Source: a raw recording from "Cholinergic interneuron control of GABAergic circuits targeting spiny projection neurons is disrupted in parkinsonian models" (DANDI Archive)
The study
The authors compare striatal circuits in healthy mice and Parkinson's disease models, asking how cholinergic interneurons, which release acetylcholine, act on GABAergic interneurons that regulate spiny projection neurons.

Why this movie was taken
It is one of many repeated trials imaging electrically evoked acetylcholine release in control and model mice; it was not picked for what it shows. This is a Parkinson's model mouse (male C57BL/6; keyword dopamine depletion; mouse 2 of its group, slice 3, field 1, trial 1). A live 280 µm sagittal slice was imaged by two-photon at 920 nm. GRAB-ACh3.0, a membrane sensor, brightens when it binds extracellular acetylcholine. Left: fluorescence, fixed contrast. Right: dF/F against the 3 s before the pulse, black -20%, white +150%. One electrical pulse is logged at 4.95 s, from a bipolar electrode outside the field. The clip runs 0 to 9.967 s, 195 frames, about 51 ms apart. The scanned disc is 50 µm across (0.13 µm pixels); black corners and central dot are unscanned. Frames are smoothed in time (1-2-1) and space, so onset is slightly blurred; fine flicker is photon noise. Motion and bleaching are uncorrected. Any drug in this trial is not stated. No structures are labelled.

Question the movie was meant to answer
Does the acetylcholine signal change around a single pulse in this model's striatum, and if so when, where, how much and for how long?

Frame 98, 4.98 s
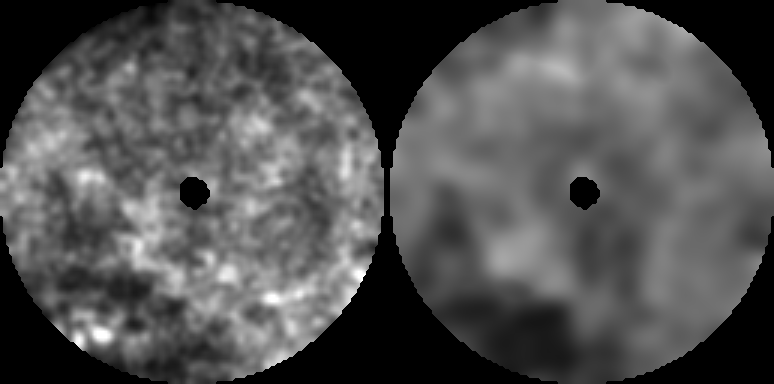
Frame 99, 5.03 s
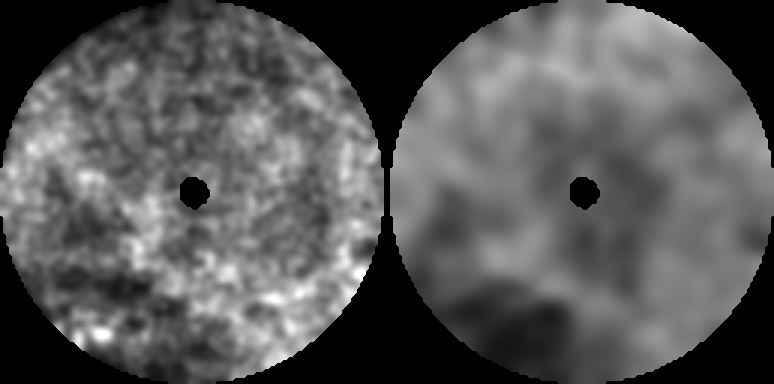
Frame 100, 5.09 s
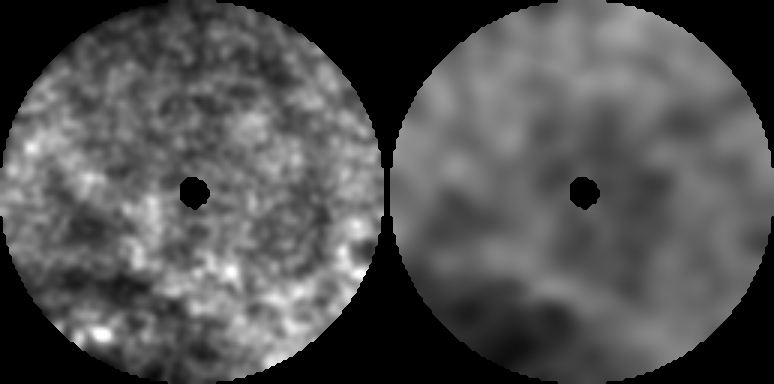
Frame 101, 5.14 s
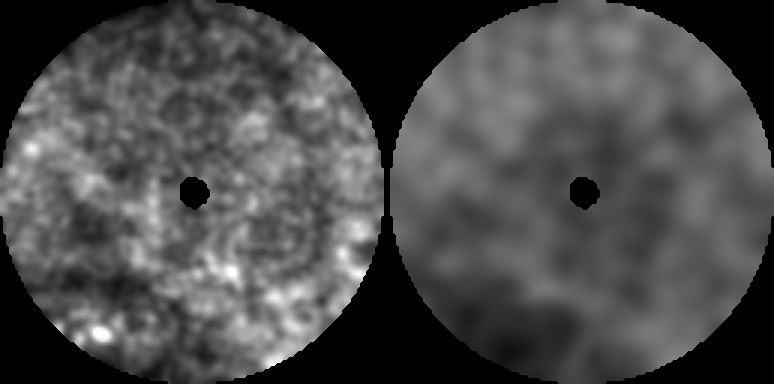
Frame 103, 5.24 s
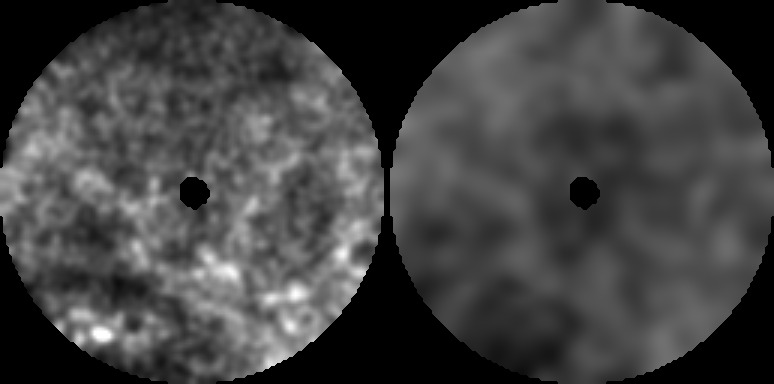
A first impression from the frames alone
Soma-sized patch reports almost no acetylcholine while its neighbours rise strongly. Seen: dF/F stays within a few percent of baseline with a fairly abrupt edge, while nearby neuropil reaches about 55-65%. The patch extends beyond the clump, and its fluorescence is at or above the field average, so lack of light does not explain it. Known: diffusible acetylcholine should reach several micrometres in 0.1 s unless it is hydrolysed. Inference: a cell holding autofluorescent material or internalised sensor is likeliest. A pocket with no release or with strong hydrolysis is less likely but biologically more interesting. The clump alone could be lipofuscin or a lysosome-rich cell; the unresponsive tissue beside it is harder to explain.

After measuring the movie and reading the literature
Bright cell-sized patch barely follows an acetylcholine pulse
In one mouse brain slice, one glowing patch about the size of a cell hardly changed while tissue around it lit up with acetylcholine, perhaps because its glow comes from material inside a cell that cannot sense acetylcholine outside it, though that cause was not tested.

What could not be tested comes first. No repeat trial of this field, second colour, focal stack, agonist or stain was available, so the cause is a guess.

What is seen is one patch in one trial. A pulse raises the field by about 44-46%. One area at the lower left border, 131 µm² and about 13 µm across, rises by only 4.3% although its baseline light is 1.2 times the field mean. Because that outline was chosen on the response, I repeated the test choosing regions on baseline light alone. Of 13 bright regions in six movies, one, this patch, follows at 0.08 of its field's response; the other 12 follow at 0.82-1.18.

The response is small but not shown to be zero. The core follows the surrounding ring's absolute rise at 0.11 (null sd 0.04), the whole patch at 0.16. Static light added over normal neuropil would leave the full rise, so it does not suffice. The data suggest little working surface sensor there and light from another source, but an area acetylcholine does not reach would look the same.

The best guess is a cell interior holding autofluorescent or internalised material (about 60%). Granules and a small dark hole with a bright rim fit. Several measurements count against it. The soma-like dark oval in the same field follows at 0.82 of the ring. Soma-like areas in 108 and 073 have dF/F of 42% and 51%, with small absolute rises, and a bright clump in the control responds at 56%. Most bright spots, 59 of 67, also rise. One core quadrant goes slightly negative, unexplained. Debris or a damaged cell is the main rival.

Repeats are limited. No other movie has such a patch (0 of 5). Small silent bright spots occur in 2 of 5, 5 of 54 spots, none of 11 in the single control. No link to the disease model can be drawn.

Processing: three-frame smoothing and spatial smoothing blur the edge and could supply the residual response, but cannot erase a rise over 13 µm. The left panel, without the dim-pixel damping, shows the same. The display ceiling touches only the brightest bead. These are single-plane frames with no projection, and detector offset was estimated, which matters least in bright tissue. The patch is cropped by the scan border, so its true size is unknown.

The source passages I read do not mention it. PMC8973892 already shows constant autofluorescent granules lowering a sensor's response in live slices at 920 nm. What remains is one further example, with an acetylcholine sensor.

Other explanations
(a) Debris, a damaged cell near the cut surface, or a vessel with autofluorescent contents: about 18%. Fits static light, granules and rarity; untested.
(b) Static bright material above or below otherwise responsive neuropil: about 5%. Additive light alone would leave the full absolute rise; only about 0.11-0.16 remains. An opaque glowing object would fall under (a).
(c) Neuropil with working surface sensor but no release or very fast hydrolysis: about 5%. Against: tissue rises within 2-4 µm; a model gives micromolar acetylcholine 5 µm from one vesicle about 30 ms after release (PMC8878708). For: the same review cites a measured spread of about 1 µm.
(d) Fibre bundle: about 5%. The bundle-like area of 073 is also weak (12%) but dimmer, 0.69x field.
(e) Locally saturated sensor: about 3%; no antagonist test.
(f) Noise, drift, display ceiling or filtering: below 1% for the whole patch.
Other or mixed: about 3%.

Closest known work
Nearest: PMC8973892 (opened, passages). In live slices at 920 nm, autofluorescent granules in GCaMP6s-expressing microglia stay constant during UDP and lower the measured response. Same: static bright granules in a responding sensor image. Differs: calcium sensor, hippocampal microglia, granules not a 13 µm patch. Left as new: only one example in an acetylcholine-sensor movie.
PMC10624656 (opened, passages): lipofuscin-like autofluorescence in microglial lysosomes of young mice. Same: candidate material. Differs: fixed tissue, no sensor; at P60-P90 it fills about 0.1-2% of microglial volume, too little for the entire patch.
PMC12711930 (opened, passages): uneven striatal acetylcholine signals in 50 x 50 µm tiles. Differs: coarser, another sensor, in vivo.
PMC8878708 (opened, passages): acetylcholine spread; bears on rival (c).
PMC7606762 (sensor paper): tried, not available.

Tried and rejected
Withdrawn: my first count of silent spots in 3 of 5 movies. The two spots in 091 were chosen on the response; chosen on baseline, none of its 5 bright spots is silent. Withdrawn: 'almost no' working sensor in the core; a residual of about 0.11 of the ring's rise remains. Rejected: simple dilution by static light, display ceiling for the whole patch, drift, chance. Not kept: a late response right of the clump, 12% at frame 104; the wider 400-700 unit class gives 6.5% over frames 102-107 and 5.3% at the peak. Uninformative: bleaching slopes. Not counted: very dim areas of 055, where dF/F is unreliable.

